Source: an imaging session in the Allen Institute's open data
# A visual cortex that is busy on grey, hushed by speed, and rings when a pattern vanishes

One expects a moving pattern to switch visual cortex on. In this quietly sitting mouse it mostly did not. Summed over 3,137 neurons, the upper layers of primary visual cortex (V1) were about as active facing a blank grey screen as facing a strong grating drifting at one cycle per second. The grating changed which cells, and which depths, were active. Fast gratings did change the total, and they lowered it: about three quarters of the neurons fell below their grey-screen level, while a minority, concentrated at particular depths, rose.

Some of the largest changes came after the stimulus had gone. When a fast grating ended, the population rebounded. When a slow one ended, the population fell nearly silent and then rang briefly at about 5 Hz.

## The circuit and the experiment

V1 receives the retina's signals through the thalamus, whose axons end mainly in layer 4 and the lower part of layer 3. Excitatory cells in layers 2 and 3 combine these signals and send them to other cortical areas, under the control of several kinds of inhibitory neuron. Layer 1, at the surface, contains only scattered inhibitory cells among dendrites and long-range axons.

This six-month-old male mouse made the fast, sensitive calcium indicator jGCaMP8s in neurons of all classes. The indicator was tethered to ribosomes, which keeps it largely in cell bodies and reduces the glow of surrounding fibres (Grødem et al., 2023, Nature Communications). Eight planes, each 400 µm square, were imaged together at 9.5 Hz for an hour, from 35 to 319 µm deep. Most of the cells should be excitatory, but their types are unknown, and layers can only be inferred from depth.

The mouse was head-fixed on a wheel and had no task. It watched 1,120 trials, each two seconds of a grating drifting in one of eight directions followed by one second of grey; 27 trials were left blank. Two blocks varied contrast from 5% to 80% at a drift rate of 1 Hz. Two varied drift rate from 1 to 15 Hz at 80% contrast, or 25 to 375 degrees per second. Stripe width never changed, so speed and flicker rate rose together. Below, "slow" means 1–2 Hz and "fast" means 8–15 Hz, both at 80% contrast. The mouse essentially never ran, and the wheel moved faster than 1 cm/s only 2% of the time.

Six minutes of grey divided the session in half and supply the reference, the "grey level". Activity means fluorescence above each cell's estimated resting value, so percentages of the grey level are not firing rates.

## Contrast changes who is active

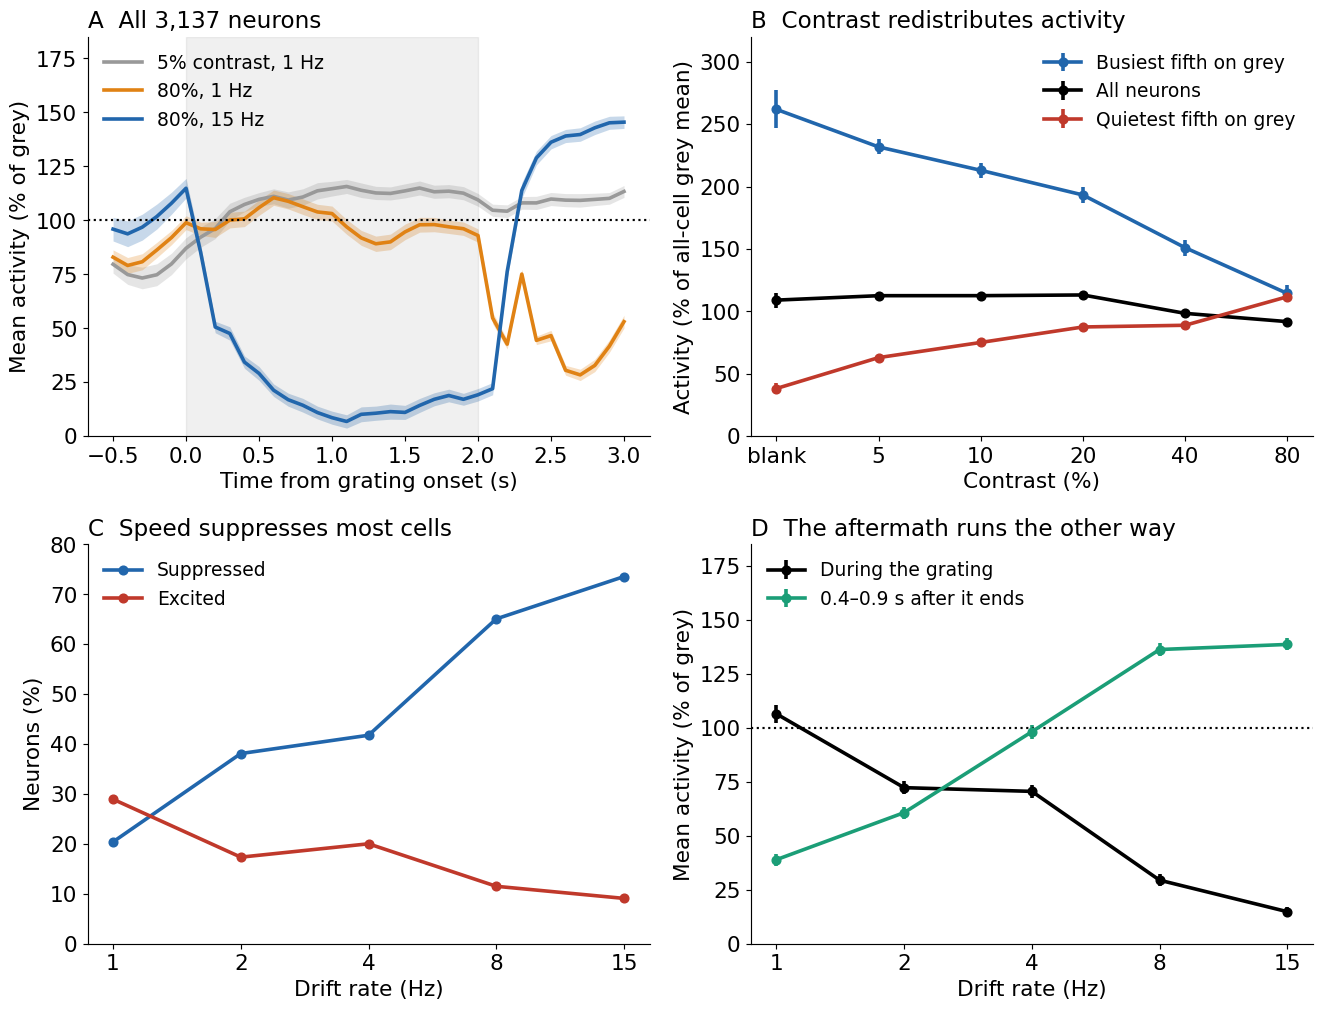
Raising contrast sixteenfold added nothing to the population's total (panels A and B). Mean activity was 109% of the grey level on blank trials, 113% at contrasts of 5–20%, 98% at 40% and 92% at 80%. The same 80% grating gave 106% when it appeared in the drift-rate blocks, so the slight decline is less secure than the absence of a rise.

The flat total averaged over depths that moved in opposite directions. At 80% contrast, cells at 76 µm rose to 176% of their own grey level, while those at 239 µm fell to 63%.

Busy and quiet cells also converged. The fifth of neurons that were busiest during the long grey period supplied 48% of all activity on blank trials, while the quietest fifth supplied 7%. At 80% contrast their shares were 25% and 24%. A cell's rank on grey predicted its rank on blank trials well, with a correlation of 0.77. That correlation fell at each step of contrast, to 0.69, 0.56, 0.44, 0.27 and finally 0.00, although the same 80% grating left 0.25 in the drift-rate blocks. Spiking inferred from the calcium signal shifted less completely: the busiest fifth's share fell from 61% to 36%, and the correlation only to 0.50. A strong grating thus reshuffled much of the resting pecking order.

The probable mechanism is feedback inhibition that grows along with the input, a well-established principle of cortical circuits known as normalisation. Cells that gain excitation from the grating rise. Cells that were already active, and gain little, feel only the added inhibition. Inhibition itself was not measured here.

## The faintest grating is already fully legible

A flat total did not mean a weak message. At just 5% contrast, 45% of neurons distinguished among the directions, compared with 66% at 80% contrast. The population identified which of the eight directions was shown on 107 of 108 held-out faint trials, against 12% when the labels were shuffled. A random hundred cells managed 71–88%, depending on how they were read out.

Many neurons preferred faint patterns. Of the 1,625 cells clearly excited by some grating in the contrast blocks, 44% responded best at 20% contrast or less. Cells that preferred 5% in the first half of the session responded almost four times more strongly to 5% than to 80% in the second half. Even so, the code for direction carried over: the patterns that marked each direction at 80% contrast identified it on 95% of the faintest trials. Sixteen times the contrast made the direction signal only about 1.4 times larger, but it also bought time. The signal reached half its plateau in about 0.19 s at 80% contrast and 0.33 s at 5%.

Low-contrast preference is known in layer 2/3. Millman et al. (2020, eLife) found that inhibitory VIP cells respond at low contrast and inhibitory somatostatin cells at high contrast, and proposed that the first raise the circuit's gain by restraining the second. That study found running to strengthen the low-contrast responses. This mouse shows that they can be abundant without running.

## Fast motion suppresses three cells in four

As drift rate rose from 1 to 15 Hz, the fraction of neurons significantly below their grey level, averaged over directions, climbed from 20% to 74%. The fraction above it fell from 29% to 9% (panel C). At 15 Hz, mean activity was only 15% of the grey level, a figure that probably exaggerates the loss because half the cells sank below their estimated resting value. Inferred spiking fell to 43%, still a large drop. A cortex that merely failed to follow fast motion would have stayed at its grey level. Only at 76 µm were the suppressed cells a minority, 41%.

Suppression was quick, half complete in about 0.15 s, and lasted as long as the grating. It was also indiscriminate: 84% of suppressed cells were below their grey level for all eight directions. It reached 95% of the busiest fifth of neurons. The quietest fifth, which had little to lose, contained most of the cells that were excited.

The suppression belonged to the cells. Of those suppressed in the first half of the session, 99% were again below their grey level in the second. Measured against the interleaved blank trials, 63% were suppressed at 15 Hz. Even with the entire signal of the surrounding tissue subtracted, which also removes any stray screen light, 48% dropped when a 15 Hz grating began.

One explanation is that inhibitory cells follow fast input better than most excitatory cells do. Forty-six neurons, 1.5% of the population, behaved as such cells should, rising for fast gratings in every direction. Their identity is a guess. Alternatively, fast gratings may withdraw a steady drive that the thalamus supplies on grey, and this session cannot separate the two accounts.

## The cells that respond to speed lie in bands

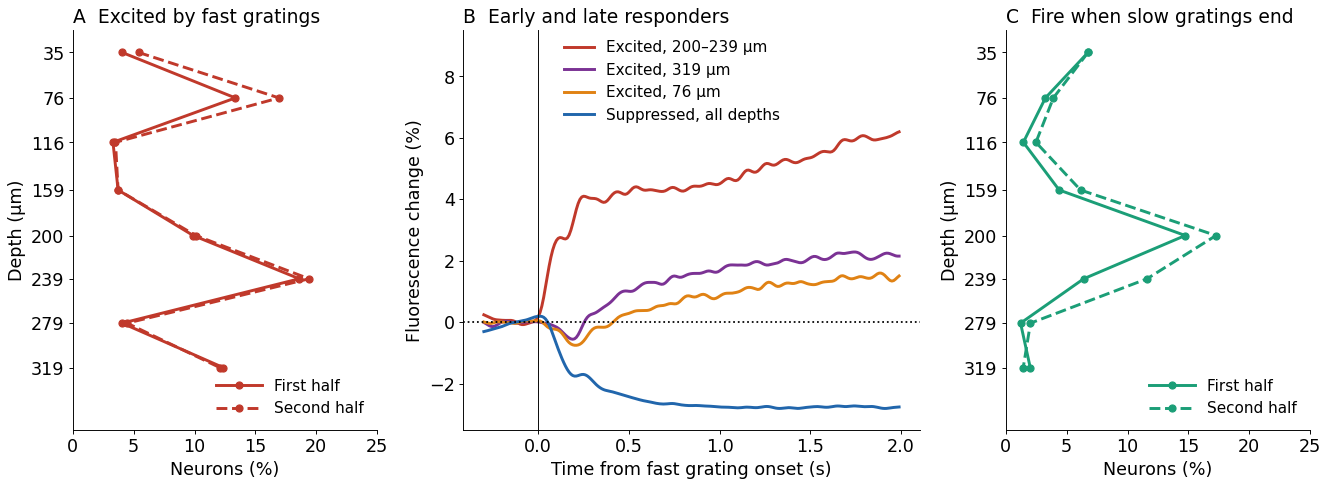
The 342 neurons excited by fast gratings were unevenly stacked. They made up 19% of cells at 76 µm, only 4–5% at 116 and 159 µm, 12% at 200 µm and 22% at 239 µm. Forty micrometres deeper they were down to 5%, and at 319 µm they returned to 14%. The same zigzag appeared among cells of similar brightness and in each half of the session, where fewer trials reveal somewhat fewer cells (panel A). Leakage between simultaneously scanned planes does not explain it, because cells with no neighbour at the same spot in the partner plane responded about as often.

Within most planes, clustering was weak. At 319 µm, however, 24% of cells responded in one half of the field and 4% in the other. Cell bodies were larger in the responsive half, so this plane may cut obliquely into a deeper layer.

The bands also differed in timing (panel B). At 200–239 µm, 72 of the 166 excited cells were already responding about 0.1 s after onset, and the group reached half its final response at 0.18 s. These cells were sharply selective for orientation, with a median of 0.76 on a scale from 0 to 1. At 76 and 319 µm, only 3 of 105 responded that early. Those groups first dipped with the suppressed majority and then climbed slowly, reaching half their response at 0.79 and about 0.5 s. Their selectivity was broader, 0.38 and 0.33, although their smaller signals make that comparison less certain.

Responses in mouse V1 are known to differ between planes only 50 µm apart (O'Herron et al., 2020, eNeuro), but a profile with several peaks was unexpected. A plausible guess is that the early band lies near the border of layers 3 and 4 and receives fast thalamic input directly. The late bands would then be recruited through cortical connections as the initial inhibition eases. With one plane per depth in one mouse, the exact spacing needs confirmation.

## When a slow grating ends, the circuit rings

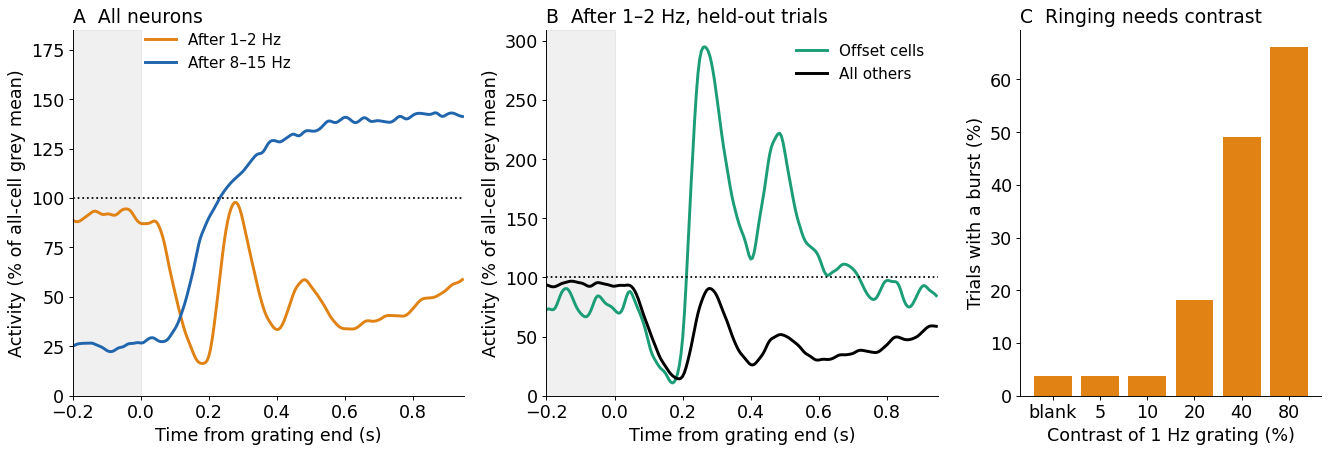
The disappearance of a slow, strong grating set off a stereotyped sequence of two cycles (panel A above). Population activity collapsed to a trough at 0.18 s, surged back to about the grey level at 0.28 s, fell again at 0.40 s and peaked more weakly at 0.48 s. The 0.2 s spacing corresponds to about 5 Hz. It was the same after 1 Hz and 2 Hz gratings, so the circuit was not continuing the rhythm of the stimulus. The first peak arrived at all eight depths within about 25 ms.

On 73% of 320 such trials, the first burst, measured from its troughs, exceeded 99% of comparable fluctuations on grey. That happened on only 1 of 27 blank trials, and on 7% of trials after the same gratings began. The burst needed contrast, following 4% of gratings at 5–10% contrast, 18% at 20%, 49% at 40% and 66% at 80% (panel C). It also faded with speed, from 85% of trials at 1 Hz within the drift-rate blocks to a fifth or fewer at 8–15 Hz.

The ripple was detectable in 41% of neurons, or 16% with the surrounding signal fully subtracted. In most it only briefly interrupted a silence. A smaller set of 267 "offset cells", 8.5% of the population, rose above both their grey level and their level during the grating. Cells picked this way in the first half of the session peaked at about three times the population's grey level in the second (panel B). Offset cells made up 21% of neurons at 200 µm but only 3% at 279 and 319 µm (panel C of the depth figure shows each half of the session). Among cells of similar brightness the band was broader, spanning 159–239 µm. Their burst was about equally large after every direction, including their preferred one.

Electrical recordings show that a 3–6 Hz rhythm is prominent in V1 of awake, immobile mice, and it may be a counterpart of the primate alpha rhythm (Senzai et al., 2019, Neuron). The ringing here may be a short bout of that rhythm, seen in individual cell bodies. In keeping with this, the burst followed 77% of slow gratings when the mouse had been still and 53% when it had just moved. A likely mechanism is that the abrupt change triggers strong inhibition, from which thalamic or cortical cells escape together, recruiting inhibition again. Familiar stimuli also promote 5 Hz oscillations (Gao et al., 2021, Journal of Neuroscience). The burst grew only slightly over this hour, which is too little to show learning. An afterimage or a reflex blink could contribute to the trigger.

## The same grey screen leaves cortex in opposite states

Between 0.4 and 0.9 s after a grating ended, the screen was always the same grey, yet activity differed threefold. It stood at 45% of the grey level after slow gratings and 137% after fast ones, compared with 110% after blanks. The aftermath crossed the grey level near 4 Hz (panel D of the first figure). Release from fast motion was half complete in about 0.19 s. Then 37% of neurons overshot their grey level, and 19% exceeded even the stricter standard of the blank trials.

If the overshoot were a motion aftereffect, cells should fire most after motion opposite to their preference. On average they rebounded about equally after preferred and opposite motion. The preceding direction could still be read from the population on 66% of fast trials, but lingering calcium in the excited minority might account for that.

Cells may instead spring back from their own inhibition. The most suppressed cells recovered their fluorescence last, but in the final quarter second of grey they overshot about twice as far as the least suppressed. Cell by cell, however, suppression barely predicted overshoot, so a shared shift in excitability is also possible. One guess is that slow gratings tire the excitatory pathways, whereas fast gratings tire whatever does the suppressing. A slower version may have followed the change of block. When the long grey period began, activity averaged 125% of the grey level for the first 40 s and settled within two minutes. That transition happened only once, shortly after a restless spell.

## Layer 1 follows the smallest movements

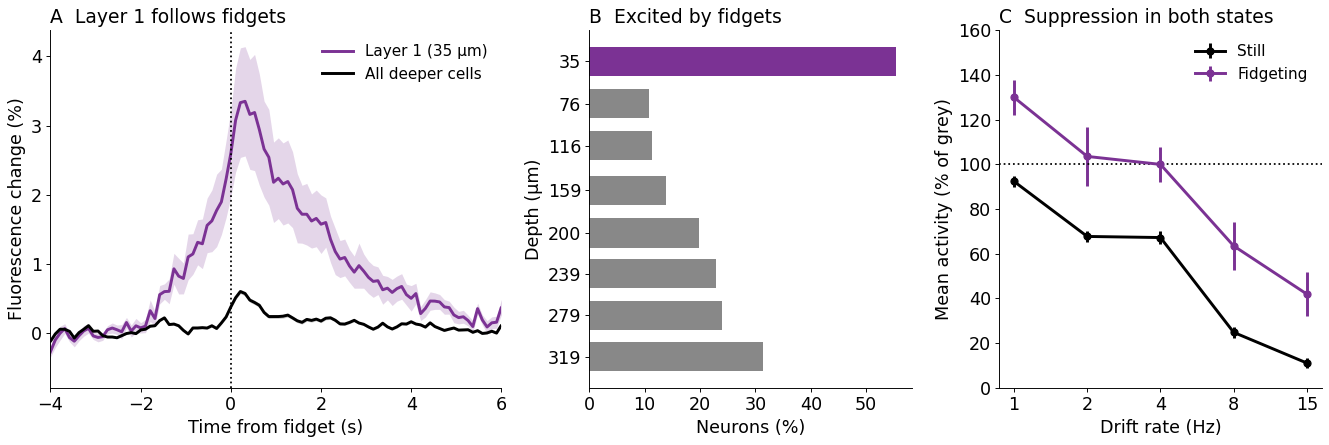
Although the mouse did not run, it nudged the wheel in 109 separate fidgets, typically reaching about 1 cm/s. These excited 41 of the 74 cells in the sparse top plane, presumably layer 1, or 55%, against 19% of deeper cells (panels A and B). The mean response in layer 1 was more than seven times larger, with ten cells supplying about two thirds of it. It began roughly 1.5 s before the movement became clear, although faint stirrings of the wheel filled part of that interval, and it took several seconds to fade. The tissue around these cells did not brighten, which argues against brain motion as the cause.

Fast gratings pushed the same cells the other way, suppressing 35 of the 41, much as they suppressed 71% of deeper cells. What set layer 1 apart was its sensitivity to the animal's state. Its cells probably receive arousal signals from neuromodulatory and long-range axons. In auditory cortex, a major class of layer 1 cell inhibits the dendrites of pyramidal neurons and is itself restrained by somatostatin cells (Abs et al., 2018, Neuron). A similar arrangement would fit here.

During strong gratings, the whole population was more active when the mouse fidgeted, by a similar amount at every drift rate (panel C). Activity during 1 Hz gratings rose from 92% to 130% of the grey level, and during fast gratings from 18% to 53%, so speed suppressed the circuit in both states. The lift depended on the stimulus. At 5% contrast it was only from 112% to 120%, and during the few fidgets in the long grey period activity fell, from 104% to 85%. Arousal may therefore strengthen visual drive, or ease the inhibition that strong patterns recruit.

## What this one session supports

In this mouse, V1 had a substantial resting pattern that visual input first rearranged and then, at high speed, largely removed. The band at 200–239 µm stood out twice, through largely different cells: it responded first to fast motion and supplied 162 of the 267 offset cells.

The grey level is that of a lit screen in the middle of an hour of stimulation. Activity in the 20 s before the very first grating was lower, 58–78% of that level depending on the measure, so a rested cortex might show more net excitation. No pupil or eye measurements were available, which leaves drowsiness and eye movements untested. Even a fidget tipped strong 1 Hz gratings into net excitation. A running mouse, or smaller patterns that engage less inhibition from the surrounding visual field, might well strike a different balance.

